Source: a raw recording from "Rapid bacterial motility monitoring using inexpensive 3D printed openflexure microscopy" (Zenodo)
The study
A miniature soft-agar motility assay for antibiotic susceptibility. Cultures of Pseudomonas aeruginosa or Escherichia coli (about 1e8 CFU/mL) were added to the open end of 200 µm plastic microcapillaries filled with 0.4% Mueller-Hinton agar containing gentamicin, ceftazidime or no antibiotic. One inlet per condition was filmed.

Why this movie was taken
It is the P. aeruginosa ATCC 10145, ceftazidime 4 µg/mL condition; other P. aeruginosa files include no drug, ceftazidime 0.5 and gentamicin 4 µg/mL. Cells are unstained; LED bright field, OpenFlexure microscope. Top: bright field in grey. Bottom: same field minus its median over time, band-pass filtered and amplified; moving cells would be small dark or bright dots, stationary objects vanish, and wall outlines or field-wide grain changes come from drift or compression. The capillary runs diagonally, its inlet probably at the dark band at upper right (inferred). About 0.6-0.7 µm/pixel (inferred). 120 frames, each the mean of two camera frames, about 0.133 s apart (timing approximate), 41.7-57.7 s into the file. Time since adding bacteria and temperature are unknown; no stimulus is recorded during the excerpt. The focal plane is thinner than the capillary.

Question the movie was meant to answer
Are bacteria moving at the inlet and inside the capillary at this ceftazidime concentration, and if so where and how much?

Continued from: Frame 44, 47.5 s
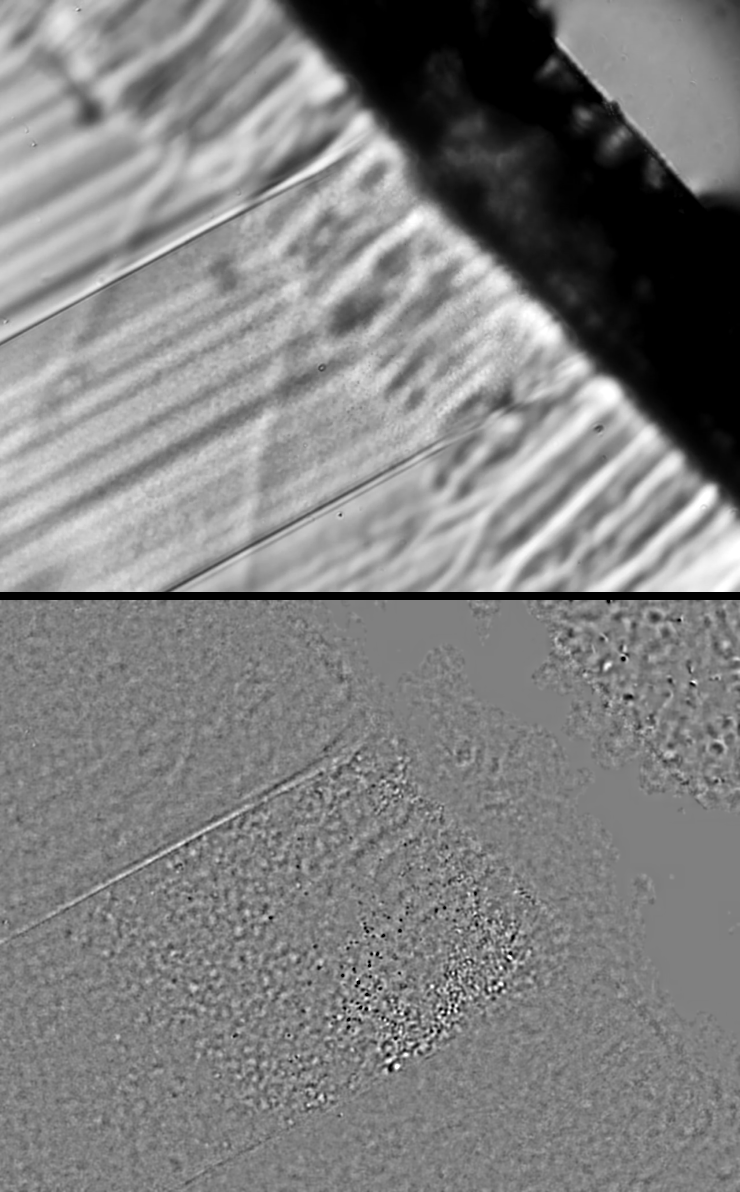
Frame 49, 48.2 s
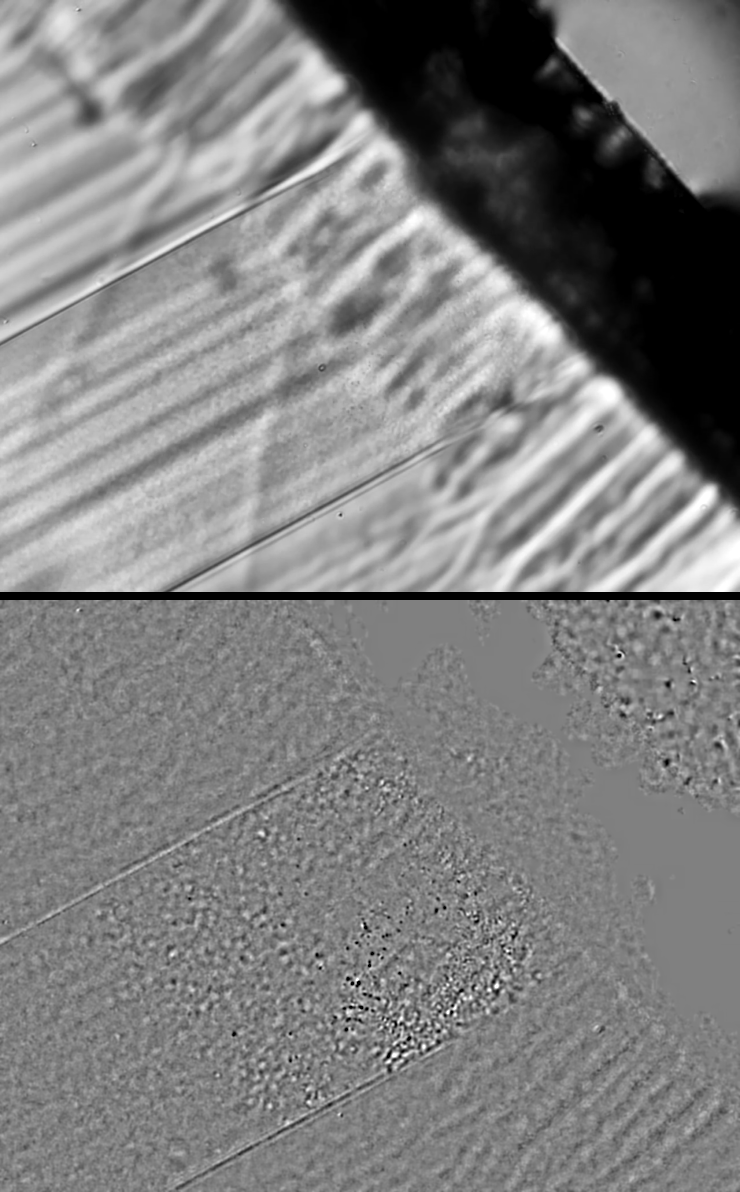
The cells near the wall remain confined to small local movements over these 0.7 s, and the population does not advance. The loose groups at the deeper edge of the crowded zone stay recognisable at every step, and Brownian wandering or restraint in pores is enough to explain them. In mid-lumen, the cell that set off at about 47.1 s seems to continue, faintly, by several more micrometres toward the inlet end. Two conspicuous cells in the outside fluid stay near their places, while the travelling cell or clump there advances almost 4 µm.

The cells near the wall appear small and sharp, while those deeper in the lumen and toward the opposite wall appear broader and paler, as out-of-focus bacteria would. The dense patch is therefore probably partly a slice of the population lying in the focal plane, which strengthens the earlier doubt that it marks true crowding. The sparser-looking interior may hold more cells than it shows.

The capillary outlines strengthen and fade between steps, so small stage or focus shifts probably cause some of the cells' flicker, which should not be counted as motility.

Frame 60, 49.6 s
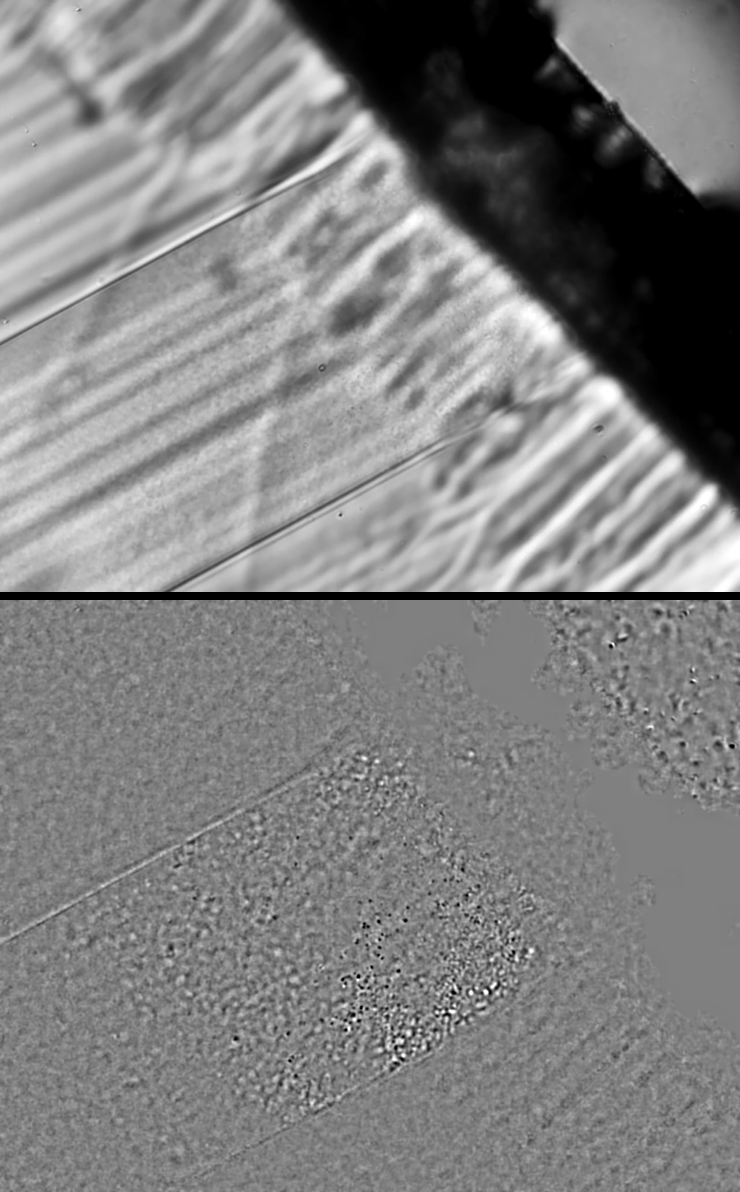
The cells near the wall are slowly reshuffling, with no run followed among them and no advance of the population. Over 1.4 s the patch at the deeper edge of the crowded zone stays in the same place. Its cells can be matched across short steps, but their spacing has loosened and changed by the end, with no shared direction. Such gradual, independent wandering is what diffusion predicts, roughly one to two micrometres for a free rod in this time. It also suggests that these cells are not locked rigidly into the gel but have some free fluid around them. Pores average only about 0.7 µm in 0.2% agar (PMC13188907) and should be smaller at 0.4%, so the gel near the inlet is probably loosened or partly liquid.

In the outside fluid, the conspicuous cell or clump travels another 8 µm or so, at nearly 6 µm/s. This is slower than a typical run but too steady and far for diffusion. The capillary walls fade as the stage or focus settles, so fainter cells by the end need not mean cells have left. Fast, blurred swimmers remain possible.

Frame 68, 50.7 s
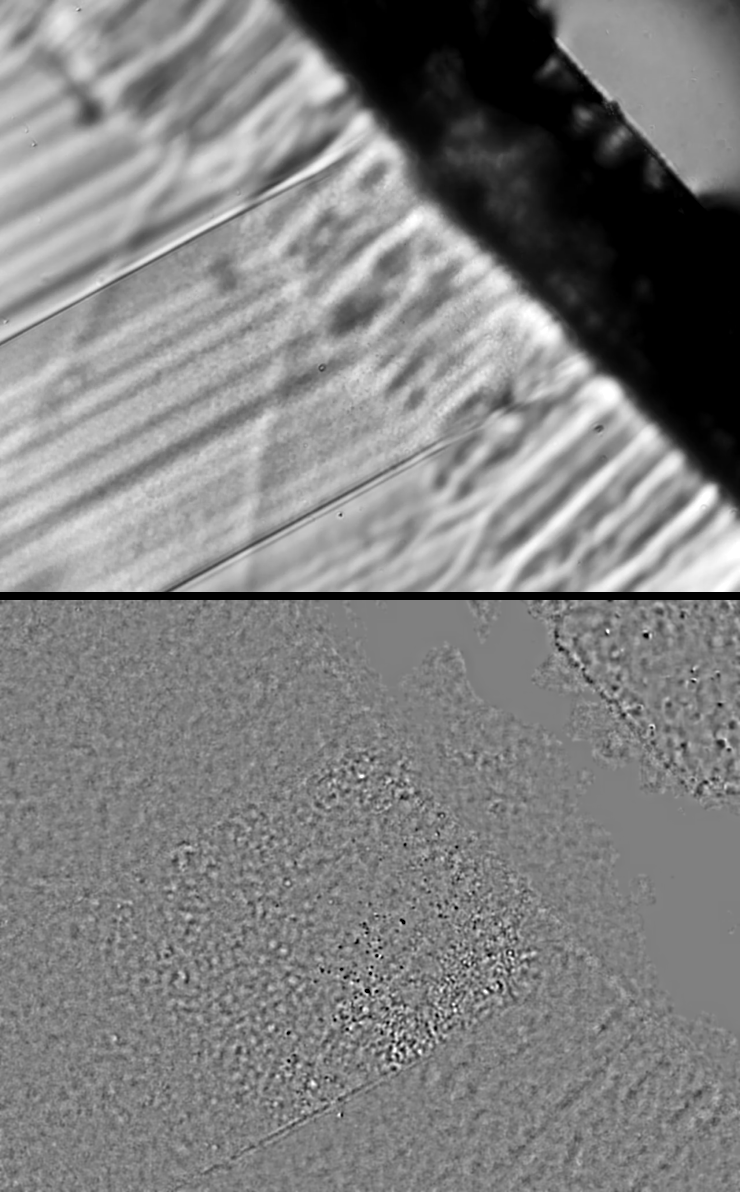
The cells near the wall continue to wander locally, and the population makes no net advance over this 1.1 s. Members of the group at the deeper edge of the crowded zone shift by about a micrometre, as Brownian motion within fluid-filled spaces would produce. In mid-lumen, one faint cell moves steadily by about 7 µm early in the interval, so a few cells inside may be propelling themselves. By the end fewer dots stand out near the wall, but one capillary wall fades while the other sharpens, so a small stage or focus shift probably accounts for that rather than cells leaving.

In the outside fluid, swimming is clear. A small, sharp cell runs in a nearly straight line for about 15 µm at roughly 14 µm/s, and another crosses near the travelling cell or clump at about 20 µm/s. The clump itself goes the other way by about 8 µm, and two other conspicuous cells barely move. One current could not carry neighbours in such different directions and speeds, so at least the two small cells are probably driven by their flagella.

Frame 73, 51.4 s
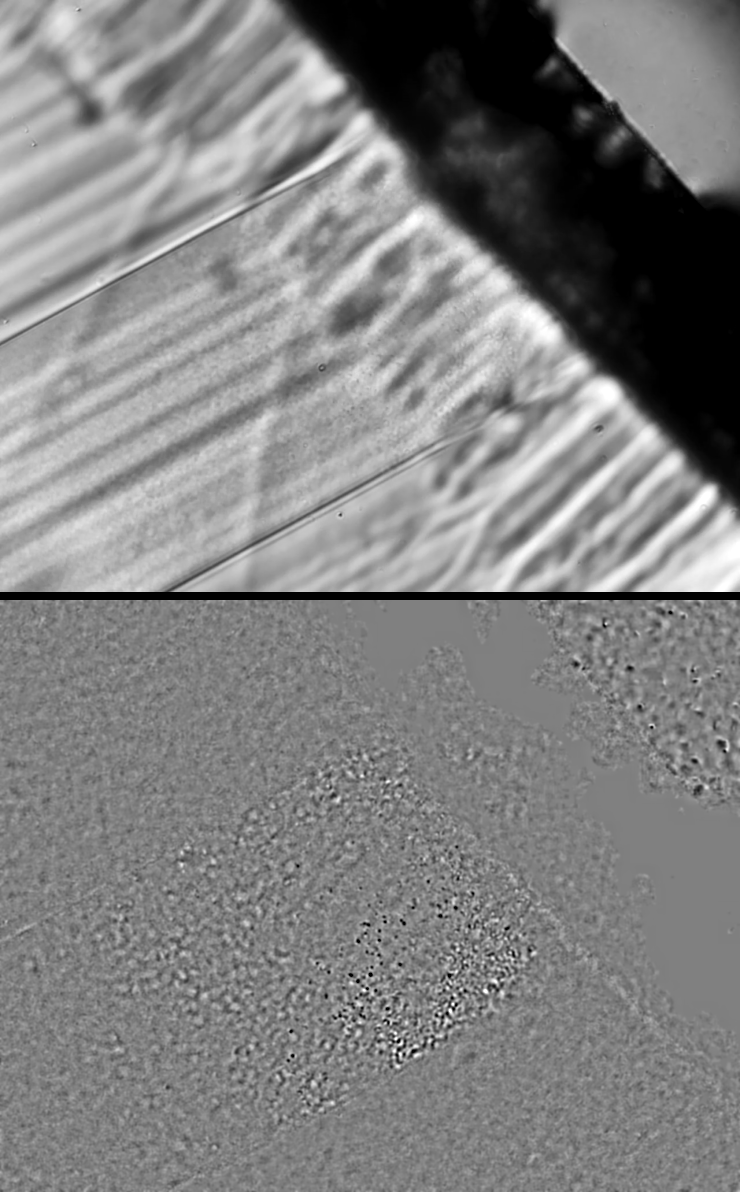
A cell inside the capillary makes an unmistakable swimming run. It appears beside a stationary cell at the deeper fringe of the crowded zone at about 51.0 s and heads toward the near wall, covering roughly 10 µm by 51.4 s, about 24 µm/s. One frame shows it drawn out along its path, as a fast cell would be across two averaged camera frames. Diffusion would move a free rod less than a micrometre in this time, so its flagellar motor is driving it, and ceftazidime has not abolished swimming in every cell.

Most cells near the wall still wander by about a micrometre, and the population does not advance over these 0.7 s. Broad, pale dots deeper in the lumen become easier to see by the end, but the edges of the capillary and dark band also strengthen and fade. Cells already there are therefore probably coming closer to focus, rather than a front moving inward.

In the outside fluid, the travelling cell or clump turns from bright to dark, probably through a change of depth or focus, while continuing for about 5 µm, so its propulsion or drift has not stopped.

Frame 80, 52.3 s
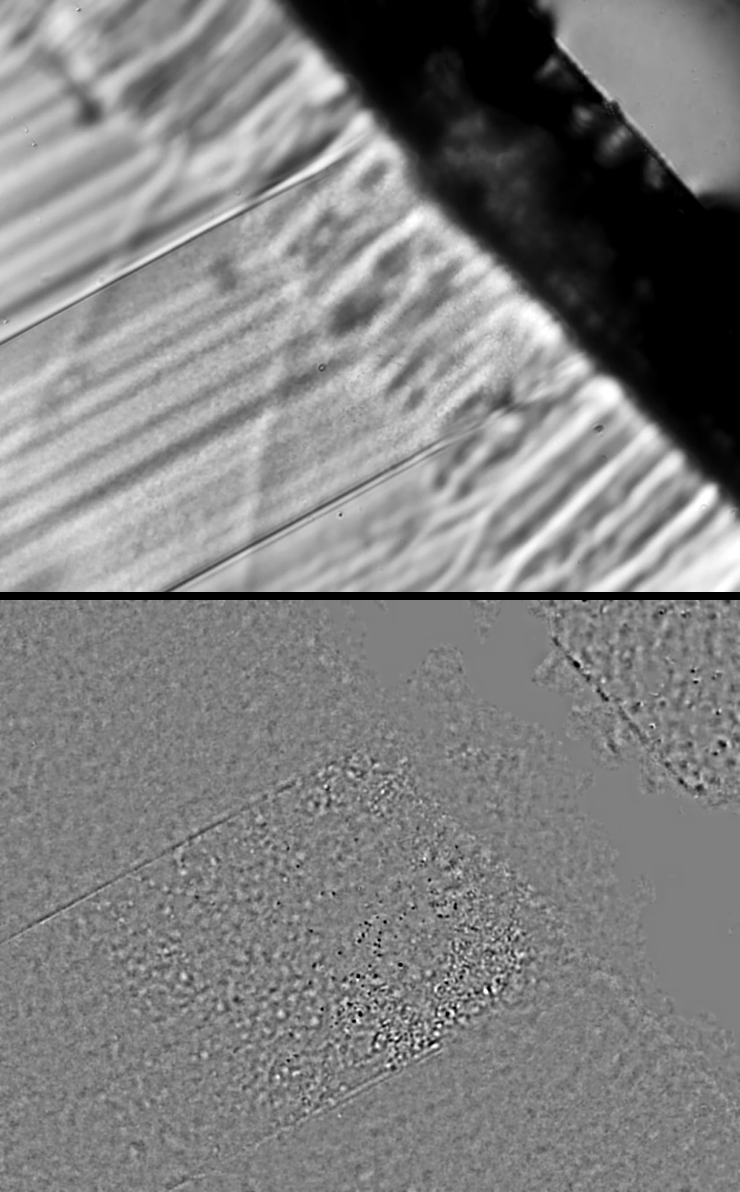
The swimming cell inside the lumen finishes its run and parks. It covers several more micrometres toward the wall, about 16 µm in all since 51.0 s, stops by about 51.8 s and then holds its place. A run that ends in a standstill is how a flagellated cell caught in a pore or against an obstacle would behave. The rest of the group at the deeper edge of the crowded zone keeps jostling by about a micrometre, and the population makes no net advance over these 0.9 s.

A long-resident cell could have arrived by such runs. Diffusion alone would typically take many hours to carry a rod one capillary width, 100-200 µm, so unless the assay had run that long, most cells probably swam in earlier or were drawn in with fluid where the agar is loose at the inlet.

In the outside fluid, a small bright cell streaks some 16 µm in half a second, about 30 µm/s, the usual speed of *P. aeruginosa* in liquid (PMC13188907). Another cell sets off more slowly, at about 10 µm/s. Many cells at the group's edge sharpen together midway, and conspicuous cells outside fade as the wall outlines strengthen, so a focus or stage shift is likelier than arrival or departure.

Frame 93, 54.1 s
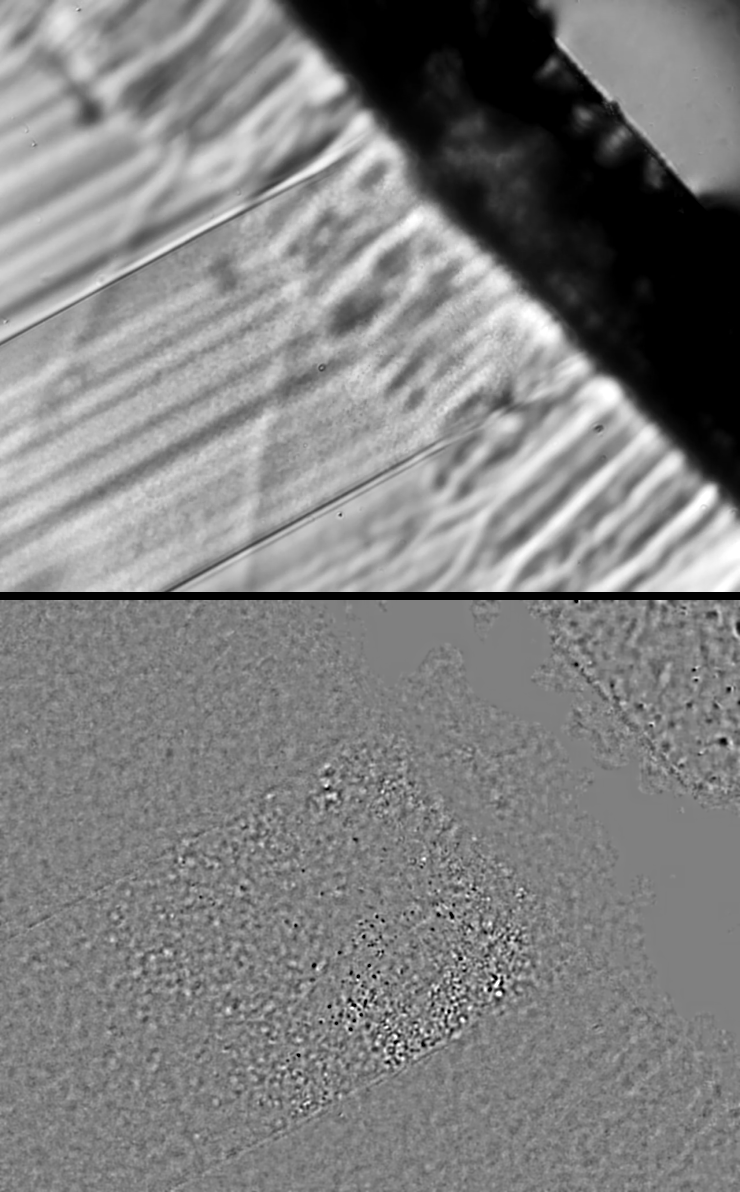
The cells near the wall spend another 1.8 s, the longest step so far, wandering without clear swimming progress. The group at the deeper edge of the crowded zone can still be matched throughout, its spacing changing gradually by a micrometre or two with no shared direction. Diffusion would move a free rod about this far, whereas sustained swimming would take it tens of micrometres away. The population does not advance.

The outside fluid is livelier. A small, elongated bright cell swims about 22 µm in 0.8 s, nearly 28 µm/s, in an almost straight line, and another cell moves steadily by about 17 µm at 10 µm/s. At least two conspicuous cells near them stay within a few micrometres, so one shared flow cannot explain these movements, and active swimmers mix there with cells that are immotile or stuck.

A patch by the opposite wall near the inlet gains contrast at the end. It is probably out-of-focus cells changing depth, not a demonstrated arrival.

The cells remain compact. Since ceftazidime acts mainly on growing cells, exposure may have been short or the cells may hardly be growing. Low energy could limit both growth and swimming, but that is a guess.

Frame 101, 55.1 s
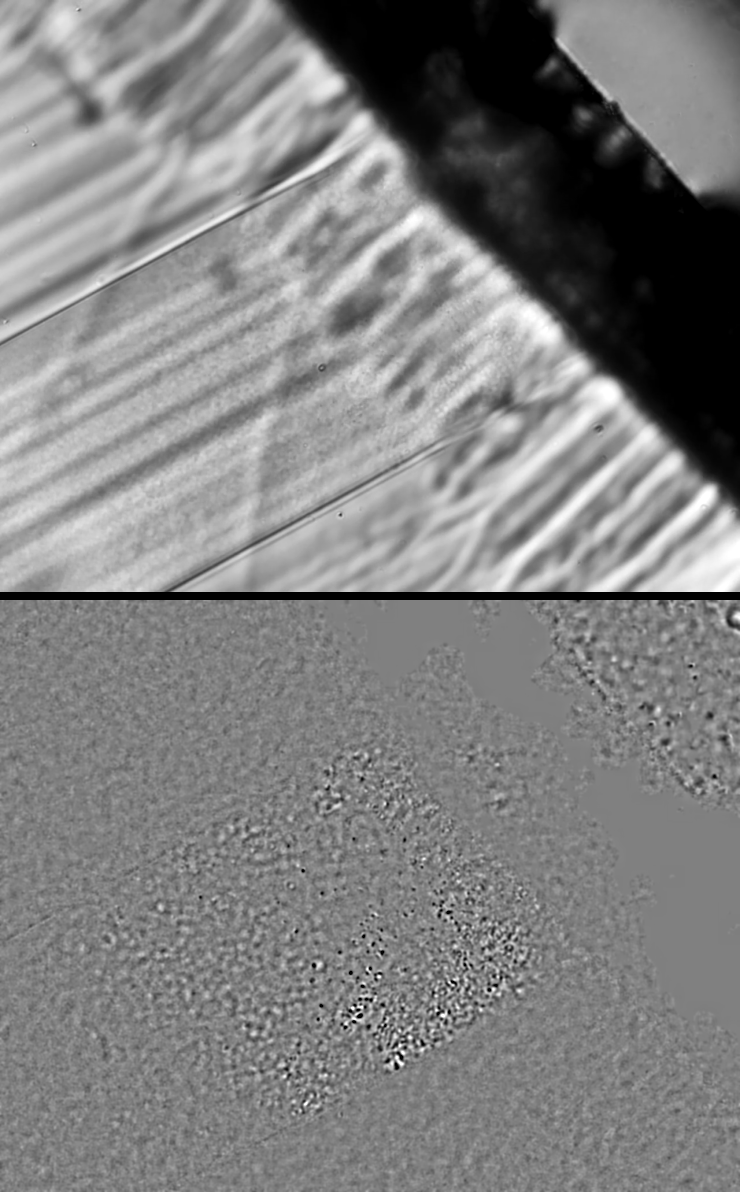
The cells near the wall keep wandering without clear swimming progress, and the population does not advance in this second. Compact groups at the deeper edge of the crowded zone can still be matched from step to step, with spacing changes of roughly a body length, as diffusion would give in fluid-filled spaces. Fewer cells stand out beside the wall at the end, but its outline fades too, so a small focus or stage shift is likelier than departure.

The new event is in the outside fluid, where a large, ring-like body enters from the field edge over the whole second, advancing about 6 µm. It spans nearly 10 µm, so it is probably a clump or bubble, or a strongly defocused cell, rather than a rod in focus. A small cell nearby keeps travelling by about 10 µm in the same second, while two others hardly move. A current carrying the ring would have to be local or confined to some depths, and the small cell may be swimming slowly.

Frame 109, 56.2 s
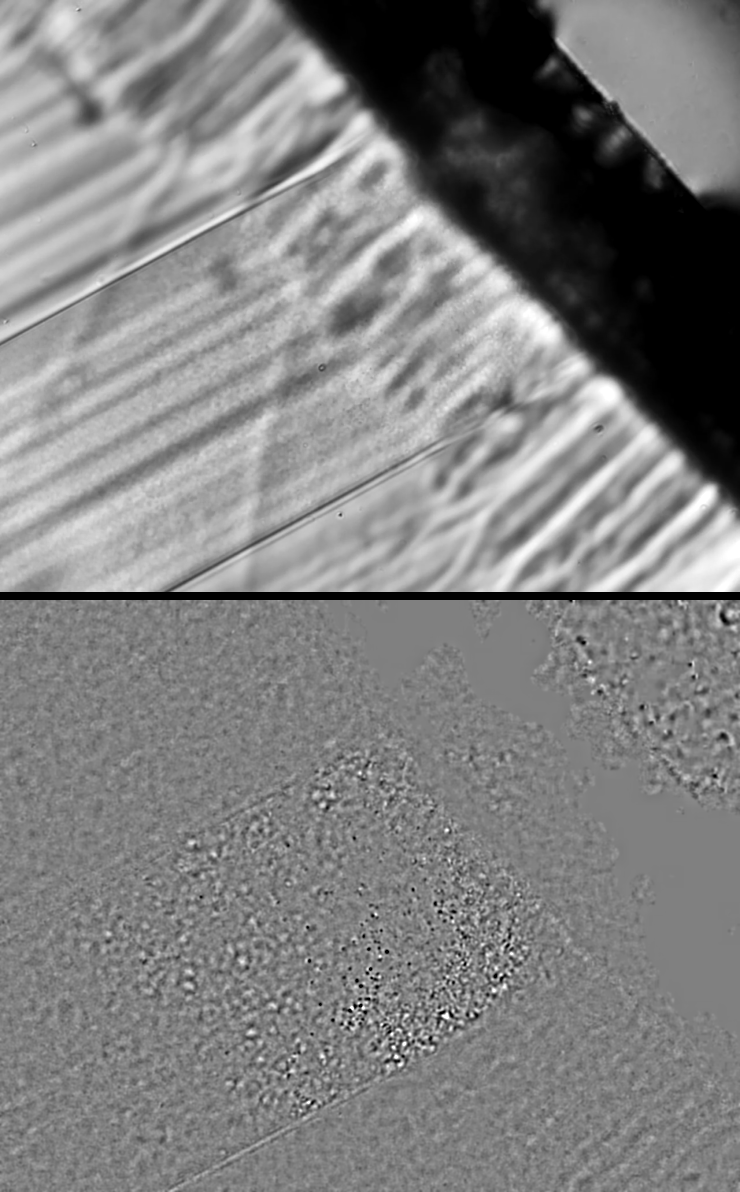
The cells near the wall continue their local wandering for another 1.1 s, and the population makes no net advance. The group at the deeper edge of the crowded zone can be matched at each step, most members shifting by about a micrometre, as diffusion would allow without flagellar thrust. The dense patch beside it looks paler at the end, but the lower wall outline appears in that same step, so a small stage or focus shift probably explains this better than cells leaving.

In the outside fluid, the ring-like body moves about 4-5 µm further in from the field edge, nearly all of it in the first 0.7 s, and then stops. That is too slow for a typical *P. aeruginosa* run, and too far for diffusion of something nearly 10 µm across, so slow drift is likelier; its size also suggests a clump or bubble. A small cell passes close by at roughly 13 µm/s and reaches the field edge, whereas two conspicuous cells barely move. Flow alone would have to vary sharply between neighbours, so slow swimming is a good alternative for the small cell.

